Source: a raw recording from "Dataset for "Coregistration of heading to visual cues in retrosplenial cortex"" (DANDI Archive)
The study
The authors image calcium activity in posterior dysgranular retrosplenial cortex of awake head-fixed mice inside a round, air-floated chamber with visual cues on its wall, to study how the sense of heading relates to visual landmarks. Local excitatory neurons or incoming axons are imaged while heading relative to the wall changes.

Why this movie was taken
It is one of many recordings made under different cue and rotation conditions, not selected for its content. A motor turns wall and floor around male mouse SKKS080; the wall has one black cue on a noise pattern. This is the first rotation block, lit according to the protocol. Excitatory neurons express GCaMP6s (Emx1-Cre), brighter when calcium rises with firing. Left: two-photon fluorescence. Right: dF/F against each pixel's 25th percentile in the clip, -17.9% (black) to +181.6% (white). Each frame averages 4 raw frames, about 0.4 s apart, 0 to 59.6 s (timed at 10 raw frames/s as in the paper; the file states about 20). Pixels are 2.18 µm, about 785 µm per panel. Heading starts at 174 degrees; full turns end at 12.5, 26.0, 39.2 and 53.4 s. Cue position is not recorded. Sideways motion is corrected; sudden whole-field changes can be focus shifts. Bleaching is not corrected.

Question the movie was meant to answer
Does activity of individual retrosplenial neurons relate to heading relative to the chamber, and is any such relation repeated across turns?

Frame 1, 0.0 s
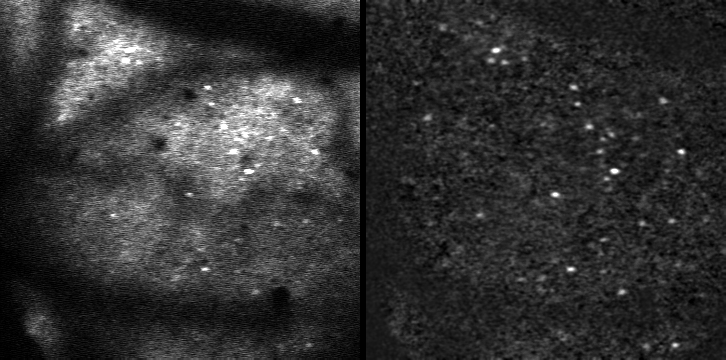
The dysgranular retrosplenial cortex lies at the dorsal midline and exchanges signals with visual cortex, anterior thalamus and the hippocampal formation, so its neurons can combine landmark vision with head-direction signals. Here its excitatory neurons carry GCaMP6s: spikes open voltage-gated calcium channels, the sensor binds the calcium that enters, and the soma brightens within a few hundred milliseconds and fades over a second or more. The signal therefore trails and smooths firing. Surface vessels absorb light and cast the broad dark bands, leaving windows of labelled neuropil between them; the small dark holes are probably vessels in cross-section or unlabelled cells.

The head is fixed while wall and floor turn, so visual scene and floor motion can change without normal vestibular signals of head turning. The test is whether a given neuron fires at the same heading on each turn.

At 174 degrees the network is sparsely active. Roughly twenty compact, soma-sized spots stand above their own low-activity baselines, scattered across the windows with a small cluster in the upper one, while the neuropil between them stays near baseline. These neurons could be tuned to this heading, but arousal, movement or spontaneous firing could equally explain one moment; only repeated turns can separate these.

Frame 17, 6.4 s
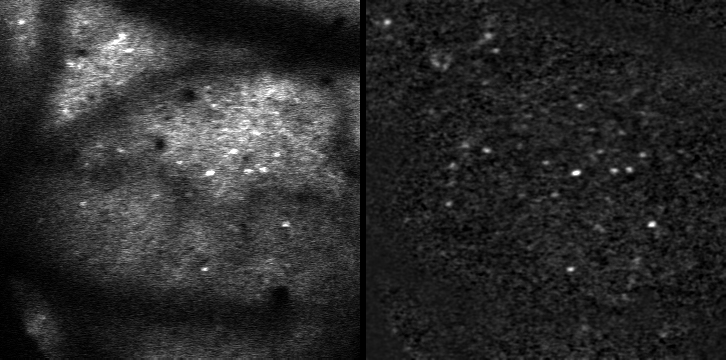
Over roughly the first half-turn, activity passes from one sparse set of excitatory neurons to another, as a heading-tuned population would do as the visual scene sweeps past. Most neurons active at the start have dimmed. A lower-left neuron switches on at 0.8 s, when heading is about 200 degrees, is brightest near 1.6 s and has faded by 4.4 s. Two adjacent spots in the upper window, probably neighbouring somata, start about 0.8 s apart, are bright together at 4.4 to 5.2 s and are nearly gone by 6.4 s. Two neurons in the central window switch on at 4.4 s, near 315 degrees: a weaker one is finished by 6 s, while a stronger one below it is still bright. Another, below and to the side, was weakly active up to 3 s and fires strongly at 6.0 to 6.4 s.

Neuropil changes by only about a tenth, far less than the cells, so individual cells are changing their firing rather than the whole field moving in focus. Not every cell follows the sequence: one central neuron and one lower neuron dip and recover, so they are active at nearly opposite headings, which argues against a single narrow preferred heading for them. Spontaneous or arousal-driven bursts could also produce this turnover, and no heading has yet recurred.

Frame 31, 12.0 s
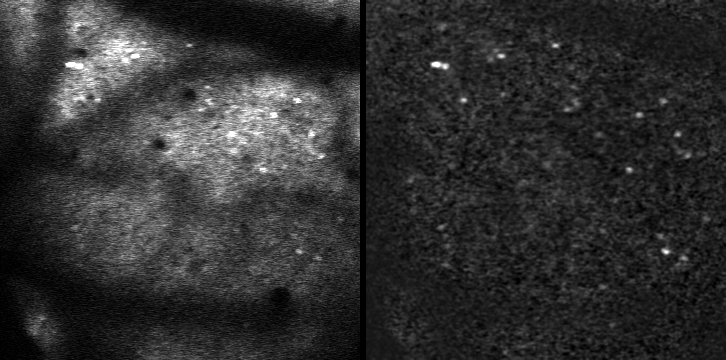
The excitatory population keeps handing activity from one sparse set of neurons to another and then falls into a quiet spell as the first turn nears its end, at 12.5 s. The central neuron that was strong at 6.4 s dims by 7.2 s, and a lower neuron drops out by 8.4 s. A scattered set then fires at 8 to 10 s, as heading passes about 40 to 100 degrees: a neuron near the upper edge of the central window with a fainter partner, one at that window's left side and one in the upper window. Patterned noise at 8.4 s makes fainter one-frame spots there unreliable, but these last longer.

From 10 to 12 s, at headings of about 100 to 165 degrees, the number of active neurons roughly halves. A neuron at the edge of the upper window stays bright through it, a close neighbour joining by 12.0 s, and a pair in the lower field appears by 11.2 s. Few neurons may prefer these headings, or arousal may have dipped. One neuron low in the central window is active at 6.4 to 7.2, 10.0 and 12.0 s, arguing against a single narrow heading preference. At an average of about 29 degrees per second, slow GCaMP6s decay broadens any apparent heading field, and the next turn must test whether the handover is heading-locked.

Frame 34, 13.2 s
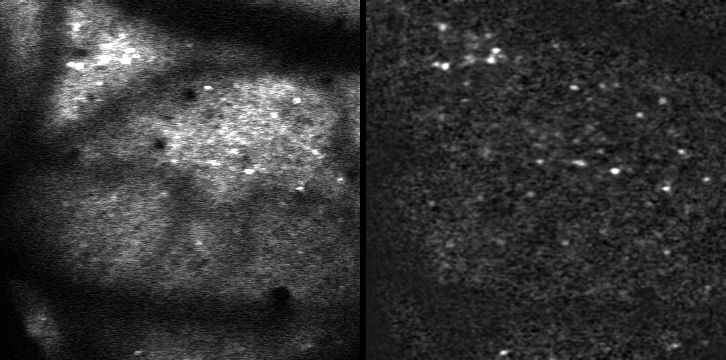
As the first turn closes at 12.5 s, the population moves to a different active set, and some of it is the set that was active at the starting heading. In the upper window, one of a tight group of probable somata is active at 12.0 s; neighbours join at 12.4 s, and two remain strong at 13.2 s. At least two of these occupy the same sites as the small cluster active at 0.0 s, so these neurons fired at both passes through about 174 degrees. One of them stayed active until nearly 9 s, however, so its tuning cannot be narrow, and one return could be chance. In the adjacent pair, the dominant neuron dims while its partner strengthens.

Several neurons along the lower central window appear together at 12.8 s, others follow by 13.2 s, and the lower-field pair fades. Neuropil brightens by a few percent at the same time, so shared visual or heading input, an arousal or movement change, or a slight focus shift could contribute to this abrupt recruitment. Two right-central neurons stay active throughout, so not every cell follows the handover.

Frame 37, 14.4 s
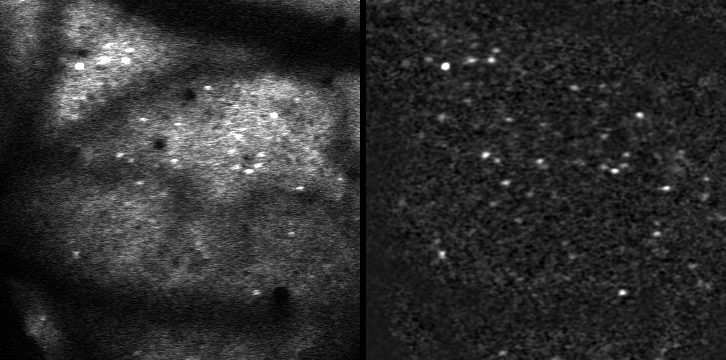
The excitatory population keeps exchanging members early in the second turn and gives its clearest repeat so far. A lower-left neuron lights up at 13.6 s and is weaker by 14.4 s. It is the site that switched on at 0.8 s in turn one, and both onsets fall near a heading of 200 degrees, as landmark or heading input would predict. Two passes could still coincide by chance, and this second bout is shorter.

The handover is staggered. In the upper window, one of the adjacent pair strengthens while its partner fades, and the nearby group weakens unevenly. On the left of the central window, one neuron rises from 13.6 s, another by 14.0 s and a third by 14.4 s, while an elongated source farther right fades. Neuropil falls by a few percent while some cells rise and others fall, so this mixed timing argues against a single focus jump. Two right-central neurons persist, consistent with broad tuning, sustained firing or slow GCaMP6s decay.

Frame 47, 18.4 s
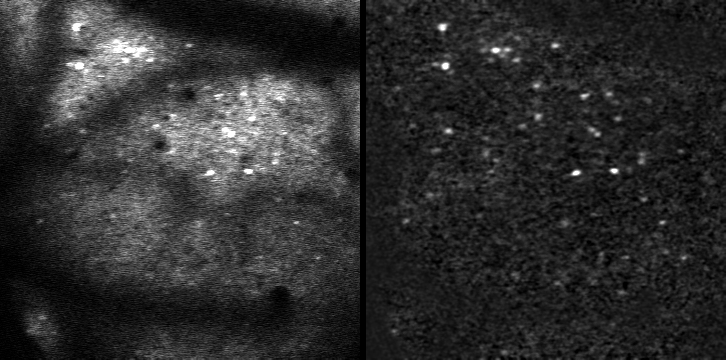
The active ensemble turns over again in the first half of the second turn, and several of the same neurons fire at the headings at which they fired in turn one. The lower-left neuron is gone by 15.2 s, and a lower-field neuron stays bright to about 17.2 s, then drops out by 18.4 s. A central neuron lights up at 16.4 s. An adjacent one and a stronger neuron below it follow from 17.2 s, at about 310 degrees; these two sites also switched on at 4.4 s, at about 315 degrees. One upper-window neuron follows the same pattern, active at 3.6 to 6.0 s and again from 17.2 s. Matching onsets in several separate neurons make landmark or heading input more likely than chance bursts.

Other neurons complicate single-heading tuning. One in the upper window, active since before the end of turn one, fades by 16.4 s and is bright again by 17.2 s; another low in the central window disappears, then returns by 18.0 s. Two preferred headings, or arousal- or movement-linked bursts, could explain this. Unequal timing makes one focus jump unlikely, but small drift may contribute.

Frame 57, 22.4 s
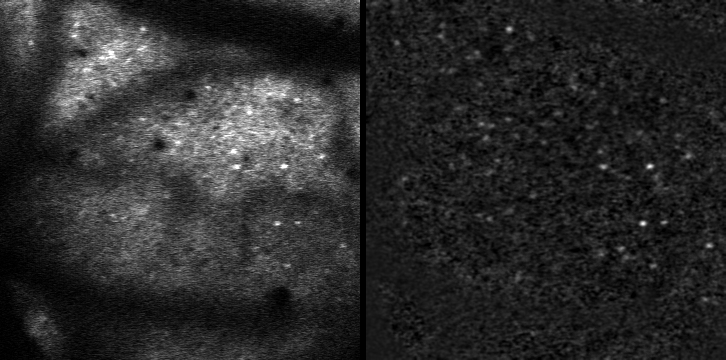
The excitatory population passes through several brief ensembles in the middle of turn two, then becomes sparse. Upper-window neurons fade first. Two neurons at the lower edge of the central window dim steadily from about 18.8 s and are nearly gone by 20.4 to 20.8 s, consistent with firing having stopped and GCaMP6s releasing its calcium. Meanwhile, two lower-field neurons are bright by 19.2 s, and further groups in the central window follow by 21.2 s.

The clearest repeat is near the central window's upper edge. The pair active there at about 8.4 s in turn one, at 51 degrees, rises again from 20.4 s and peaks at 21.2 s, at 39 degrees. A left-side central neuron and an upper-window neuron also repeat. The rotation slows at headings just past 0 degrees, so recorded heading is a better guide here than elapsed time. Heading or landmark input fits, but the slowing itself or a slight focus change could contribute, because the patch around the pair also brightens diffusely. By 22.4 s the population is sparse at about 75 degrees; in turn one the quiet spell began near 100 degrees. Few neurons may prefer these headings, or arousal may fall.

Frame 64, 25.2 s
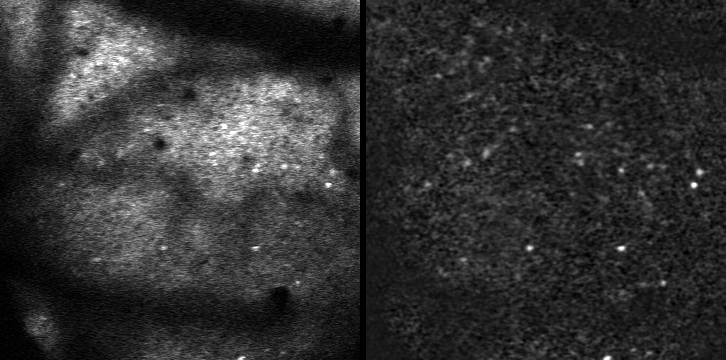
The excitatory population stays sparse to about 24 s, then recruits new members in sequence as turn two nears its end at 26.0 s. The right-central neuron stays strong to 23.2 s and then fades, while the lower-field neuron beside it dims from 22.8 s. By 24.0 s a left-central neuron, one below the central window and one at the lower field margin are active. The first two fade by 25.2 s; the third persists, so their firing, or calcium clearance, differs.

Two separated lower-field neurons emerge at about 24.4 s and are both bright by 25.2 s, at about 130 to 150 degrees. A lower-field pair also appeared at similar headings late in turn one, but those neurons lie elsewhere and stay silent now. One of the present pair was silent in turn one and the other fired at about 250 to 300 degrees, so this is not a heading-locked repeat; a similar region at a similar phase need not mean the same cells. Two neighbouring neurons at the central window's far edge stand out only at 25.2 s, when neuropil also brightens by a few percent; shared input or arousal could recruit them, but slight tissue motion may contribute.

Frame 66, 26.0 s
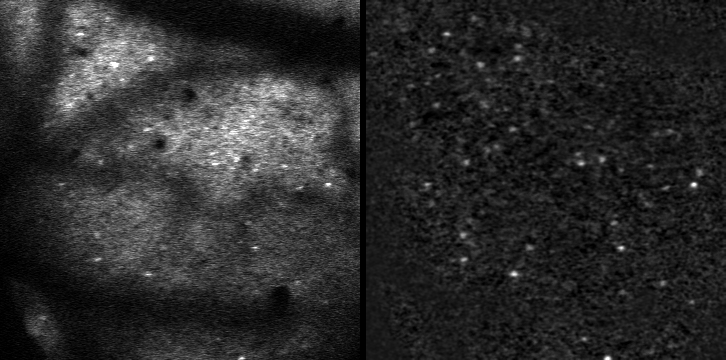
As turn two closes, the excitatory population hands over again, but the upper window does not simply repeat its earlier turn-end ensemble. One neuron there lights up by 25.6 s and at least two more join by 26.0 s, yet the tight group active at 12.0 to 13.2 s, two of whose sites were also active at 0.0 s, stays silent. Different neurons in the same window are therefore active at a similar heading, which weakens heading locking for that group. A better repeat comes from a close central pair, where one neuron fades while its neighbour brightens: the brightening site also lit up at about 12.8 s. Its peak falls at about 172 degrees now and 183 degrees then, as landmark or heading input would predict.

The outgoing ensemble declines unevenly: of the two separated lower-field neurons, one is nearly gone by 26.0 s while the other dims. Another lower-field neuron rises steeply, and two at the lower left strengthen. Nearby cells probably receive different inputs. One far-edge neuron fades while its neighbour persists. A small focus shift may contribute, and an arousal- or movement-related burst at this phase remains possible.

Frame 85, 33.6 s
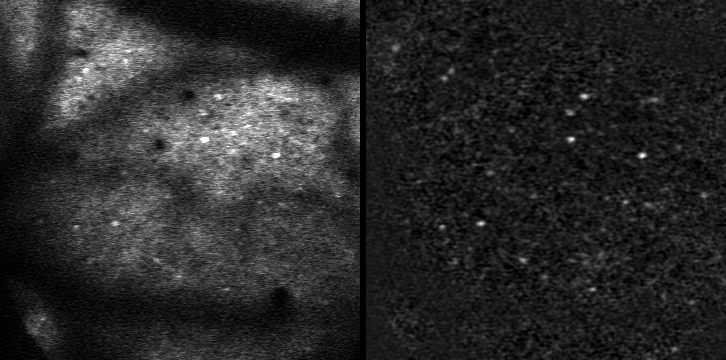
During the first 58% or so of turn three, the excitatory population again passes activity between sparse ensembles, ending in a compact central-window group. One far-edge neuron declines slowly from 28.4 s and is lost by 31.2 s. A central neuron, weak at 27.2 s, flares at 28.0 to 28.4 s and falls below half by 29.6 s, when upper-window neighbours and two lower-field cells are bright. By 31.2 s another central neuron is strong. It persists to 33.6 s, joined by 32.4 s by others, one of which has mostly faded by 33.6 s.

That persistent neuron is not the central cell that was strong in turn one; that cell, further down the window, stays silent after firing in turns one and two. A neighbour gives the real repeat: it is active at 30.8 to 32.4 s, from about 311 to 357 degrees, and fired over nearly the same headings at 4.4 to 5.6 and 17.2 to 18.8 s. Three passes make chance less likely for this neuron, while the silent one shows that recurrence is unreliable. The lower-left neuron is also silent this turn. Neuropil stays near baseline, favouring selective firing over a global arousal surge, although patterned noise could hide weak responses.

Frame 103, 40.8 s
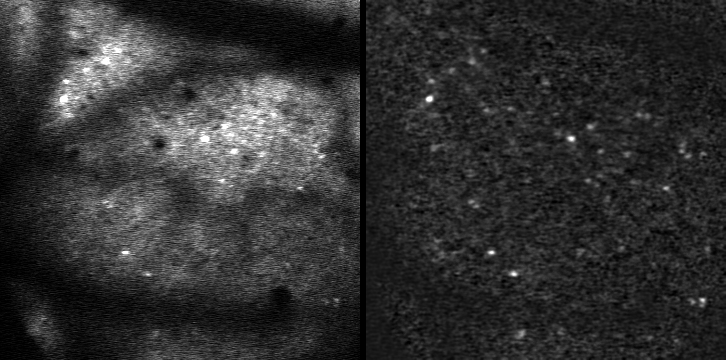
The excitatory population repeats its upper-edge ensemble, sinks into a weak, sparse phase and then recruits new neurons as turn three closes at 39.2 s. The central group fades over about a second to 34.8 s, as expected from calcium clearance. At 34.4 to 35.6 s, near 35 to 65 degrees, the pair at the central window's upper edge fires a third time, with the upper-window neuron that accompanied it in both earlier turns, though all more weakly. The sparse phase follows around 37.2 s, at about 110 degrees, close to the headings of the earlier quiet spells. A lower-field neuron fires from 35.2 s, dips by 38.4 s and recovers, bright with a neighbour at 39.6 s.

At 38.4 s two adjacent central neurons are bright; one fades, while the other persists to 40.8 s. This persistent cell occupies the site that was strong at 33.6 s, so one neuron probably fired in two bouts within one turn, which argues against one narrow preferred heading.

Upper-window neurons return from 39.6 s, with several active by 40.8 s. One of these was active soon after the end of turn one but not after turn two, so turn-end recruitment there is only loosely heading-linked, with arousal or movement still possible.

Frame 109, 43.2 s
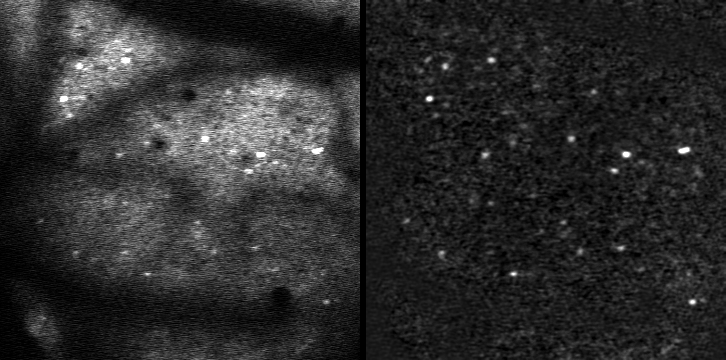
Early in turn four, the excitatory population hands over in staggered steps, so neurons start and stop firing independently. A right-central neuron lights up at 40.8 to 41.2 s and stays strong, with one below it by 42.8 s. The same neuron switched on at 14.0 s in turn two; both onsets fall near 215 degrees, although it was silent at this heading in turns one and three. A far-edge source, possibly two touching somata, flares at 42.4 s. Two left-central neurons appear by 41.6 s and are nearly gone by 43.2 s, as a third there brightens. That third neuron is the one recruited early in turn two, now active at a later heading, so left-central recruitment is not a close repeat.

The lower-left neuron that fired in turns one and two emerges only at 42.4 s, at about 261 degrees, some 60 degrees later than its earlier onsets near 200 degrees. Its tuning is therefore unstable or not set by heading alone. One upper-window neuron stays bright across some 60 degrees, suggesting broad tuning or sustained firing, while two others there join late. The persistent central neuron of the last note fades by 42.0 s and returns by 43.2 s, further evidence against one narrow preferred heading. Lower-field cells dim together at 41.2 s, where a slight focus shift may contribute.

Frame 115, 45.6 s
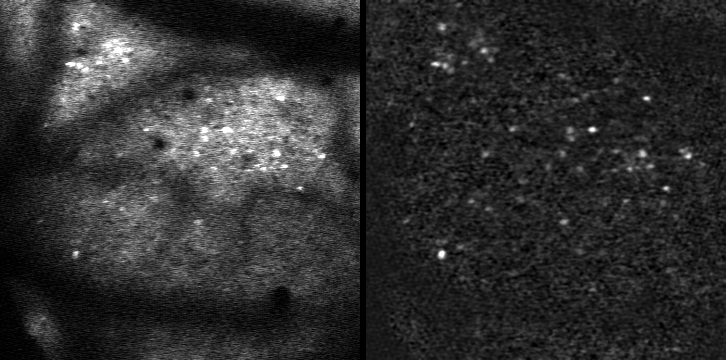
The excitatory population hands over again during turn four, and one central neuron fires at the same heading for the fourth turn running. It switches on at 44.0 s, at about 302 degrees, and stays strong to 45.6 s. The same site switched on at 4.4, 17.2 and 30.8 s, each at about 310 to 315 degrees. Four passes within roughly 15 degrees at onset make landmark or heading input the likeliest explanation for this cell, although its neighbours were less faithful. Upper-window activity continues from 44.0 to 44.8 s, but some cells there were already active.

The lower-left neuron is strong from 43.6 to 45.6 s, at headings where it had fallen silent in turn two and was fading in turn one, so it is not tightly locked to heading. The right-central neuron fades as a neighbour brightens, and the far-edge source declines gradually, consistent with firing ending and calcium clearing. Abrupt changes in the upper window and far edge at 45.6 s may include a small focus shift.

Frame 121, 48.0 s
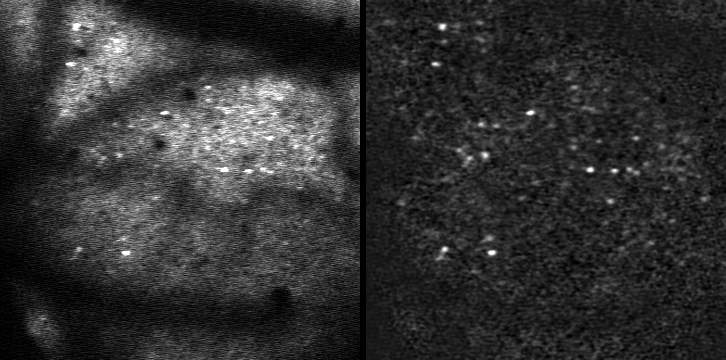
Just past the midpoint of turn four, the excitatory population hands over again, and two neurons on the left of the central window rejoin at their earlier headings. A neuron at that window's upper left lights up at 47.6 s, near 18 degrees; the same site switched on at 7.6 and 20.0 s, near 26 and 22 degrees. One farther left repeats in the same way. Such matches support heading or landmark input.

The central neuron that has fired near 310 degrees in every turn dims from 46.0 s and is nearly gone by 47.2 s, at about 13 degrees. In earlier turns it faded near 350 degrees, so this stronger burst, followed by slow GCaMP6s decay, outlasts the others by some 20 degrees. Along the lower central window, neurons join in a staggered order: one is bright by 46.4 s, another appears by 47.2 s and a third is strong at 48.0 s, so they probably receive differently timed inputs.

Two upper-window neurons persist across about 60 degrees, suggesting broad tuning or sustained firing. A left-central neuron dims and recovers, while a lower-field cell rises steeply at 47.6 s. This mixed timing disfavours one focus jump.

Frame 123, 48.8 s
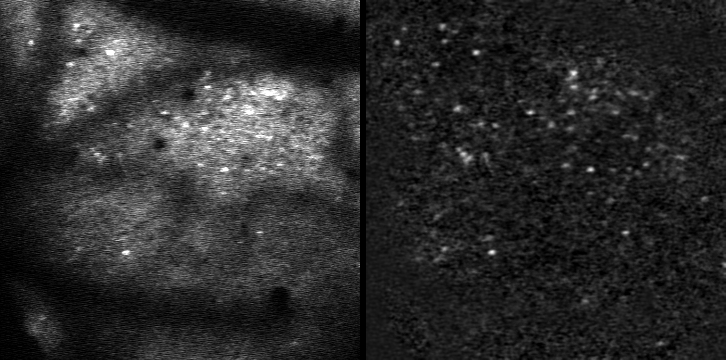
At about two-thirds of turn four, the excitatory population hands activity to the upper edge of the central window, and the same neurons fire there at the same heading for the fourth turn. Two neighbouring neurons rise by 48.4 s and the stronger brightens by 48.8 s, at about 35 to 45 degrees, when fainter cells join nearby. The pair peaked at about 40 to 55 degrees in the three earlier turns. An upper-window neuron that lights up now did so near these headings in all of them too, and the neuron at the central window's upper left also belongs to this ensemble. Repeated recruitment of separate neurons supports landmark or heading input. The rotation slows at headings just past 0 degrees in every turn and the patch around the pair brightens diffusely, so motor speed or focus could add to this response.

Along the lower central window, most neurons fade unevenly while one persists, as if their inputs end at different times. A lower-field neuron appears at 48.4 s and stays on. By 48.8 s two persistent upper-window neurons dim. A left-central cell becoming a streak suggests slight tissue or focus movement, which may exaggerate that swap.

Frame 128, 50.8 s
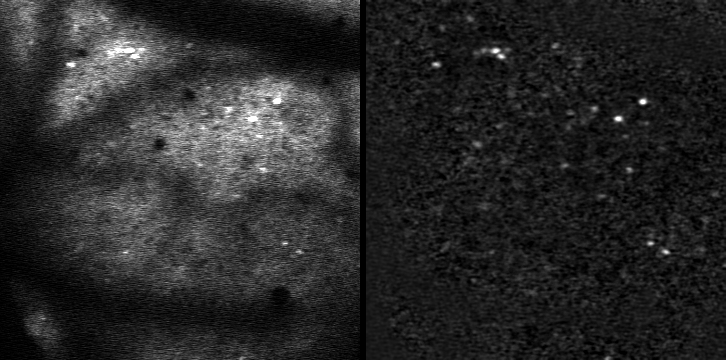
Between about two-thirds and four-fifths of turn four, the excitatory population winds down one ensemble, passes through a lull and recruits another. The upper-edge pair in the central window stays bright to 49.2 s and is nearly gone by 50.4 s. A central neuron peaks at 49.2 s and dims over more than a second, as expected if its spiking stopped and GCaMP6s slowly released calcium. The lull near 50.0 to 50.4 s, at about 75 to 85 degrees, makes four: a quiet spell fell between roughly 65 and 165 degrees in every turn. Few neurons may prefer these headings, though lower arousal at this phase could also explain it.

An upper-window neuron flares by 50.4 s; the same site had a similar onset in turn one, though not in the turns between. A tight group nearby strengthens by 50.8 s, well ahead of the heading at which it fired in turn one. A lower-field neuron is bright from 50.0 s, as it was at about 85 to 130 degrees in turn two. Its neighbour joins by 50.8 s, at about 97 degrees, and belonged to turn one's lower-field pair, which appeared near 110 degrees. These are partial repeats, each shared by two turns only. Two right-central neurons brighten abruptly at 50.8 s; shared input is plausible, but a small focus shift may contribute.

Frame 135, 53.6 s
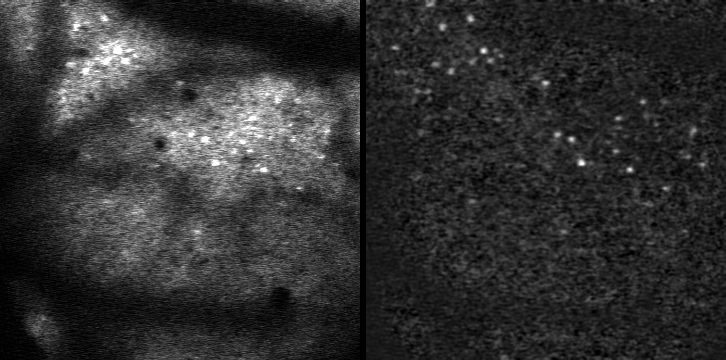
As turn four closes at 53.4 s, the excitatory population hands activity within the upper window and then to the central window, repeating earlier turn ends only in part. Two adjacent upper-window neurons stay bright to 52.0 s and then fade, while a neighbour and two separate cells there are active by 52.8 s and fainter ones join by 53.6 s. One of the fading pair had instead switched on at this heading at the end of turn one, so the window is recruited again without its full ensemble. A separate neuron at the window's edge does match, starting at about 165 to 170 degrees in both turns. Three left-central neurons then stand out at 53.6 s. One is the neuron that lit up near 180 degrees at the ends of turns one and two; it was silent at the end of turn three, so its response is repeated but not reliable.

The right-central pair stays bright to 52.0 s and dims gradually, so focus shift alone probably did not cause its onset. The lower-field pair fades by 52.0 to 53.2 s. Neuropil brightens by a few percent at 53.6 s, so arousal or slight focus movement may add to the late recruitment.

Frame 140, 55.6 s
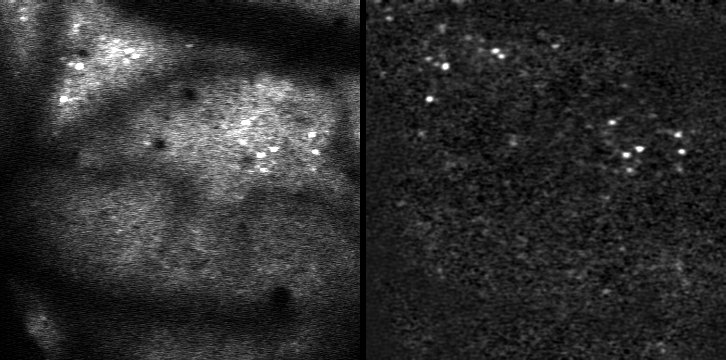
Early in turn five, the excitatory population hands over again in staggered steps, from the left-central neurons to groups at the right of the central window and in the upper window. The left-central neurons fade at different times between 54.0 and 54.8 s. On the right, two touching neurons appear at 54.0 s, one below them by 54.4 s and its neighbour by 54.8 s; one far-edge cell rises from 54.0 s and a second by 55.2 s. In an upper-window pair, one neuron leads its partner by about 0.8 s, so even adjacent cells probably receive differently timed input.

Several of these neurons also fired early in turn four, but they now start sooner. A right-central neuron starts at about 190 degrees, against 215 degrees in turns two and four. A persistent upper-window neuron shows the same advance, and the left-edge central neuron that brightens by 54.4 s starts 25 to 35 degrees earlier than in turn four. A shared advance suggests that the ensemble shifted together, perhaps with arousal or with the mouse's estimate of heading, while keeping its rough order. The lower-left neuron gives no clear repeat. The uneven timing disfavours one focus jump, while arousal remains possible.

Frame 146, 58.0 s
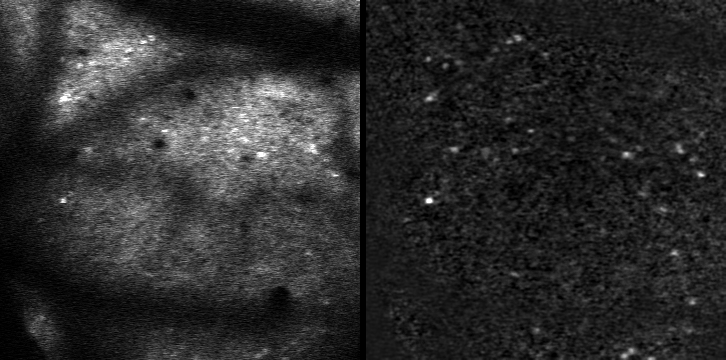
In the first third or so of turn five, the excitatory population hands activity from the upper-window and right-central ensembles to cells farther out. The upper-window pair fades from 56.4 s, while another group at that window's edge rises at 57.6 s. Of the touching right-central neurons, one is nearly gone by 57.2 s but its partner only dims by 58.0 s, so their firing probably ends at different times. A left-central neuron fires briefly at 56.0 to 56.4 s, and a new far-edge cell joins by 57.2 s. One lower-field neuron is bright from 56.4 to 57.6 s, then fades.

A lower-left neuron emerges at 57.2 s and is strong by 57.6 s, at about 295 degrees. It lies some 120 µm from the lower-left cell that fired in turns one, two and four, which stays silent. The newcomer had no comparable burst in any earlier turn, so it has no heading repeat to support it: it may be responding to something other than heading, or it may be heading-tuned but unreliable.

Staggered timing disfavours one focus jump, though smearing of a persistent upper-window neuron at 58.0 s suggests slight tissue movement.

